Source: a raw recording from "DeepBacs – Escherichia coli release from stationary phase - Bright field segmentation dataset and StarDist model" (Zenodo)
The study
The authors collected bright-field images of live Escherichia coli, outlined cells by hand, and trained a StarDist network to segment them. The deposit also holds live time series of seven fields, all in one condition with no separate control.

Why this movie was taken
It is one of those seven fields, deposited with the segmentation resource rather than chosen to show an event, so it may be uneventful. Wild-type MG1655 cells from an overnight culture were imaged on release from stationary phase. Grey is transmitted light in one focal plane (100x 1.49 NA oil objective); there is no fluorescent marker. 20 frames, nominally 2 min apart, 0 to 38 min after imaging began; the delay between release and the first frame, medium, mounting and temperature are not given, and no stimulus during imaging is recorded. The field is 480 x 480 px, about 51 µm at the authors' 0.106 µm per pixel (the file header says 0.158). The series was stabilised and cropped to its centre, with one fixed contrast. Focus varies across the field and between frames, changing how dark or sharp cells look; a smudge at upper left and recurring specks are probably dirt in the optics.

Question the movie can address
What, if anything, changes in the size, shape, number and arrangement of the cells over 38 min?

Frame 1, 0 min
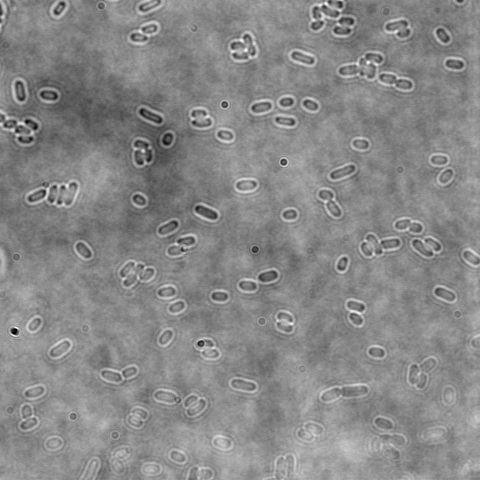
These are wild-type *E. coli*, each a rod whose peptidoglycan wall sets its shape. In other work, starving cells entering stationary phase keep dividing while growing little, which leaves short rods; ppGpp and RpoS then hold down ribosome synthesis and switch on stress protection. When nutrients return, cells rebuild their translation capacity during a lag, the MreB-associated machinery inserts new wall along the flanks, and FtsZ rings later split the lengthened cells at the middle. Cells leave lag at different times, so the movie can test who elongates, when, and whether division follows within 38 min.

At this moment the population still looks largely stationary-like. Most cells are stubby rods, roughly 1.5–2.5 µm long at the authors' scale, and some are nearly ovoid. A few are longer, so lengths already vary, but one frame cannot say whether those cells have begun growing or entered starvation longer. Many cells lie alone; others touch end to end or side by side in groups of two to about six. These may be siblings or cells that settled together, and some end-to-end pairs could be late divisions. Contrast comes from refractive index and focus, so cell darkness says nothing reliable about physiology.

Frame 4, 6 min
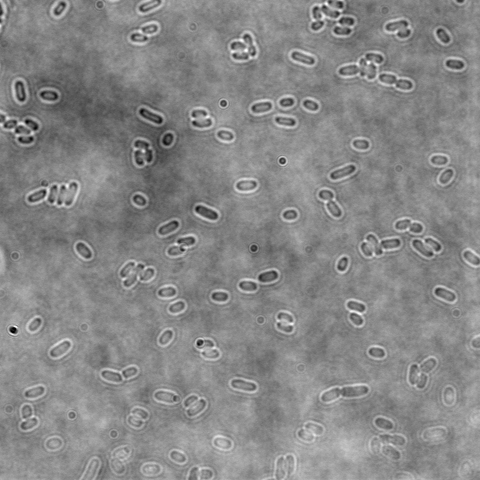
The cells are probably still in lag, or growing too slowly to resolve. Isolated rods keep the same length and outline across these 6 min, no cell gains a clear new constriction, and no pair separates. This does not prove wall synthesis is off: a 2 µm cell doubling hourly would add only about 0.15 µm. It does argue against rapid elongation across the population. Out of sight, cells leaving starvation would be expected to lower ppGpp and rebuild ribosomes before growing visibly.

The cells also keep their positions and orientations, including three parallel cells lying flank to flank with a fourth touching them obliquely, so they are probably held by the mount, with no swimming or pushing between neighbours. The dark dot on one cell of a touching pair shifts with the background specks rather than with its cell, so it is probably dirt, not an inclusion. Outlines sharpening in the blurred lower-right group reflect focus, not new cells.

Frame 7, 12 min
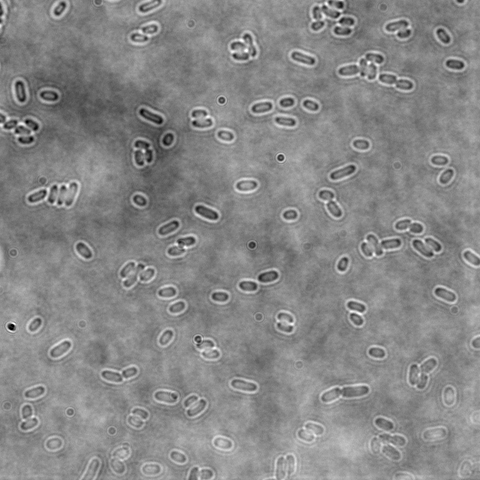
The population still shows almost no growth. Isolated short cells have gained about 0.01 µm and the longer rods about 0.02 µm beyond what focus adds to their width, and no cell pinches at its middle or separates from a neighbour. Together with the preceding 6 min, this constrains the rate: steady hourly doubling from the start would have added about 0.3 µm to a 2 µm rod. Most cells are therefore probably still in lag, or elongating far more slowly than that.

The touching cells say the same thing. The side-by-side row and the end-to-end pairs keep their angles and contacts, whereas elongating cells pressed together would tend to push or slide past one another. The dark dot has moved from inside its cell to the cell's edge, along with the other specks and without the cell, which strengthens the reading that it is dirt.

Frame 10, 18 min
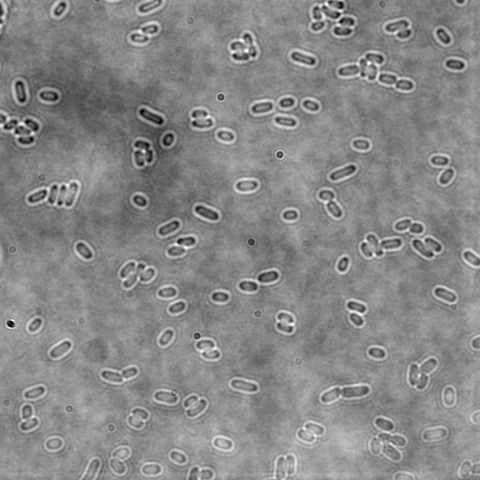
The longer cells are probably beginning to elongate, slowly. Longer isolated rods are now about 0.06 µm longer than at the start, some 2–3%, after allowing for the slight apparent widening that focus gives every outline; the short, near-ovoid cells have gained only about 0.03 µm. This is too small to see in any one cell and emerges only across many. It is far below the 0.46 µm that hourly doubling from the start would have given a 2 µm rod, so wall insertion is either slow or newly started. Consistent with this, one longer rod has come roughly 0.2 µm nearer to the ovoid cell beyond its pole.

No cell completes a division or gains a clear constriction, and the parallel row and touching clusters keep their contacts. The end-to-end pairs have not separated either, so if any are siblings, their final separation is stalled or slow. Ribosome rebuilding could be running ahead of the small change in outline, though bright field cannot show it.

The dark dot has now left its cell's dark body and lies just outside it, with the cell unchanged, as dirt would.

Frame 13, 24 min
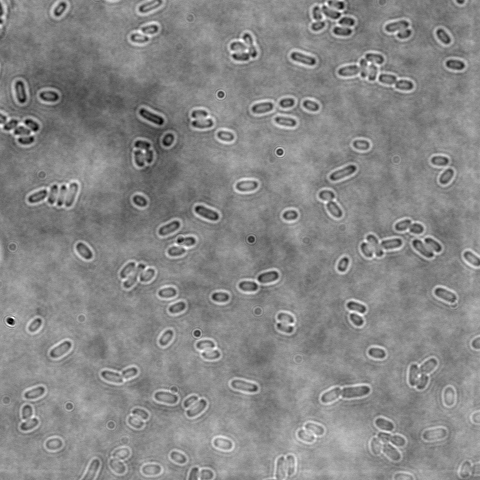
The longer rods are now elongating slowly, so at least part of the population is leaving lag. They are about 0.10 µm longer than at the start, some 4–5%, after the apparent widening from focus is subtracted; short cells have gained about 0.04 µm. From 12 to 24 min the longer rods lengthen at a pace equal to a doubling time of roughly 4–5 h, faster than in the first 12 min. Hourly doubling from the start would have added about 0.64 µm to a 2 µm rod, so this is still far from rapid growth. Flank wall insertion by the MreB-associated machinery is the likely source, but nothing here labels it.

No cell divides or gains a clear constriction. The parallel row and the end-to-end pairs keep their contacts. In the compact cluster at the edge of the field, the outermost cell has begun to tilt, by about 4–5 degrees; neighbours starting to press on it could do this, though a shift so small could also come from focus or the mount. Ribosome rebuilding is probably accompanying this early wall growth, though bright field cannot show it.

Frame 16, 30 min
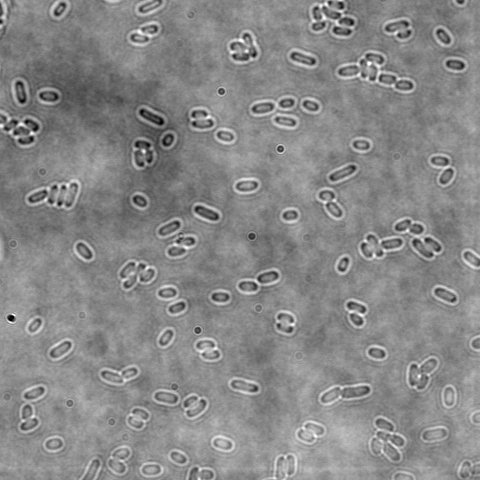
Elongation continues and is speeding up. The longer isolated rods are about 0.16 µm longer than at the start, some 7%, and gain in these 6 min alone about as much as in the first 18; their current pace equals a doubling time of roughly 3 h. Short, near-ovoid cells have gained about 0.07 µm. Hourly doubling from the start would have given a 2 µm rod about 0.83 µm, so the cells are leaving lag gradually rather than switching at once to fast growth. A rising rate is what progressive recovery of translation and wall synthesis would produce, but poor nutrients or low temperature could still be limiting it.

No cell gains a constriction or separates. The parallel row keeps its form, but in the compact cluster at the edge of the field the outermost cell has now tilted about 10 degrees from its starting angle. An isolated cell nearby does not turn this way, so neighbours lengthening against one another are probably forcing the turn. The longer rod facing an ovoid cell has also closed about 0.4 µm of the gap between them.

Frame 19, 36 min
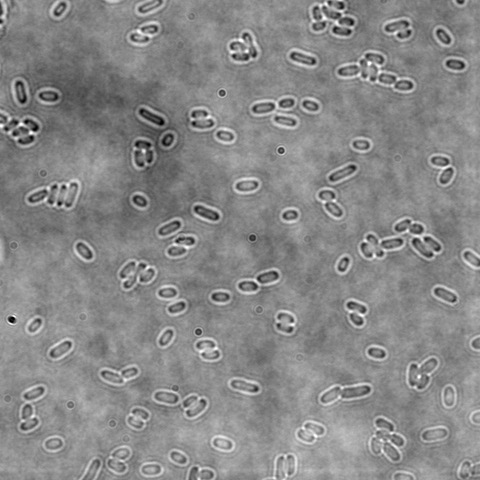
The cells are growing, and the gain is now visible in the longer rods. They average about 0.23 µm longer than at the start, some 10%, and short cells about 0.10 µm, some 6%, after the apparent widening from focus is subtracted. The longer rods' recent pace still equals a doubling time of roughly 3 h, so growth is much slower than the hourly doubling that would have added about 1 µm to a 2 µm rod from the start. Rods lengthen with little change in width, as flank wall insertion would produce.

No cell gains a clear constriction, and no end-to-end pair separates. That is expected this early: in rich medium, *E. coli* emerging from stationary phase makes essentially no divisions in the first hour (PMC8858994). The parallel row keeps its contacts, but the outermost cell of the cluster at the field's edge has tilted further, to about 15 degrees from its first orientation, and the gap between the longer rod and its ovoid neighbour has roughly halved. Elongating neighbours pushing on one another is the likely cause of the tilt.

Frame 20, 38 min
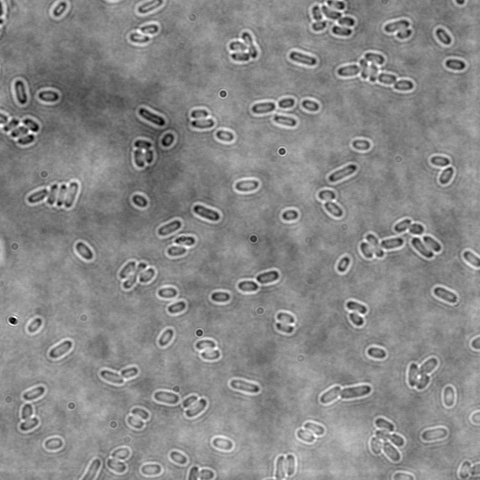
The movie ends with cells that have elongated but not divided. Two minutes is too short to judge growth, but over the full 38 min the longer isolated rods have gained about 0.25 µm on average, some 10%, and the short cells about 0.1 µm, some 6%. Over the last 12 min the longer rods lengthen at a pace equal to a doubling time of roughly 2.5–3 h, faster than before, yet far from the 1.1 µm that hourly doubling from the start would have added to a 2 µm rod. Pole caps, thought to insert little new wall, make up much of a short cell; relative to the cylindrical flank alone, both groups have gained about 15%. Long and short cells may therefore be extending their side walls at a similar relative rate, rather than long cells waking first.

No cell visibly constricts or splits, and touching groups keep their contacts. The outermost cell of the edge cluster tilts further, to about 20 degrees from where it began.

Most measured cells are therefore probably alive and growing, although osmotic swelling is not strictly excluded. Which nutrients or temperature set the pace cannot be read here.

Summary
These *E. coli* begin with a stationary-phase form: short rods and near-ovoid cells. Over 38 min they leave lag gradually, elongating at an increasing rate without dividing. In other work, cells leaving starvation rebuild translation capacity, insert flank wall with MreB-associated machinery, and divide later with FtsZ; this movie shows only the outline of that sequence.

For the first 12 min growth is barely detectable. By 18 min the longer isolated rods are about 0.06 µm longer, by 24 min 0.10 µm, and by 38 min 0.25 µm (about 10%), while the short cells reach about 0.1 µm (about 6%). The longer rods' doubling time shortens from 4–5 h at 12–24 min to roughly 2.5–3 h in the last 12 min. A gradual acceleration is also known from MG1655 placed on fresh rich medium, but there it reaches a 20-min doubling time after about an hour, at 37 °C (PMC8858994). Two other fields of this deposit show the same rising elongation.

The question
Size increases: every isolated cell measured gains length beyond its apparent widening. That small widening, about 0.05 µm, accompanies sharper focus and is probably not growth; it was subtracted, so the gains are conservative. Shape stays rod-like or ovoid, with no clear new constriction. Number shows no change from division; cells that appear in the lower right between 0 and 12 min come into focus. Arrangement is mostly kept, but crowded cells move: the outermost cell of a cluster at the edge of the field tilts by about 20 degrees, mostly after 24 min, the gap between a longer rod and its ovoid neighbour halves, and two other nearby cells come into contact by the end. With no control and unknown temperature and medium, the cause of the slow pace stays open.

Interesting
1. Longer rods gain more than short ones, even as a fraction of total length, but relative to the cylindrical flank both gain about 15%. The simplest reading is that pole caps add little wall and side walls extend at a similar relative rate in all cells. In rich medium after 20 h in culture, cells with delayed regrowth were on average smaller than those that grew at once (PMC8858994), so earlier waking of large cells remains possible. Confidence in the length gain is high, in its explanation moderate. A fluorescent D-amino acid marking new wall would separate these.

2. Many end-to-end pairs meet at an angle and stay joined or touching for 38 min. They could be siblings whose last division before starvation left them attached, or cells that settled together. Confidence that the contacts persist is high; their origin is a guess. A membrane dye, labelled FtsZ and imaging from before starvation would tell.

3. The edge cluster starts to turn as elongation becomes measurable, while isolated cells largely hold their angles. Growing neighbours are probably pushing one another, though relaxation of the mount is not excluded. Confidence in the turn is high, in its cause moderate. Compare cluster movement with and without a wall-synthesis inhibitor such as A22 or mecillinam.

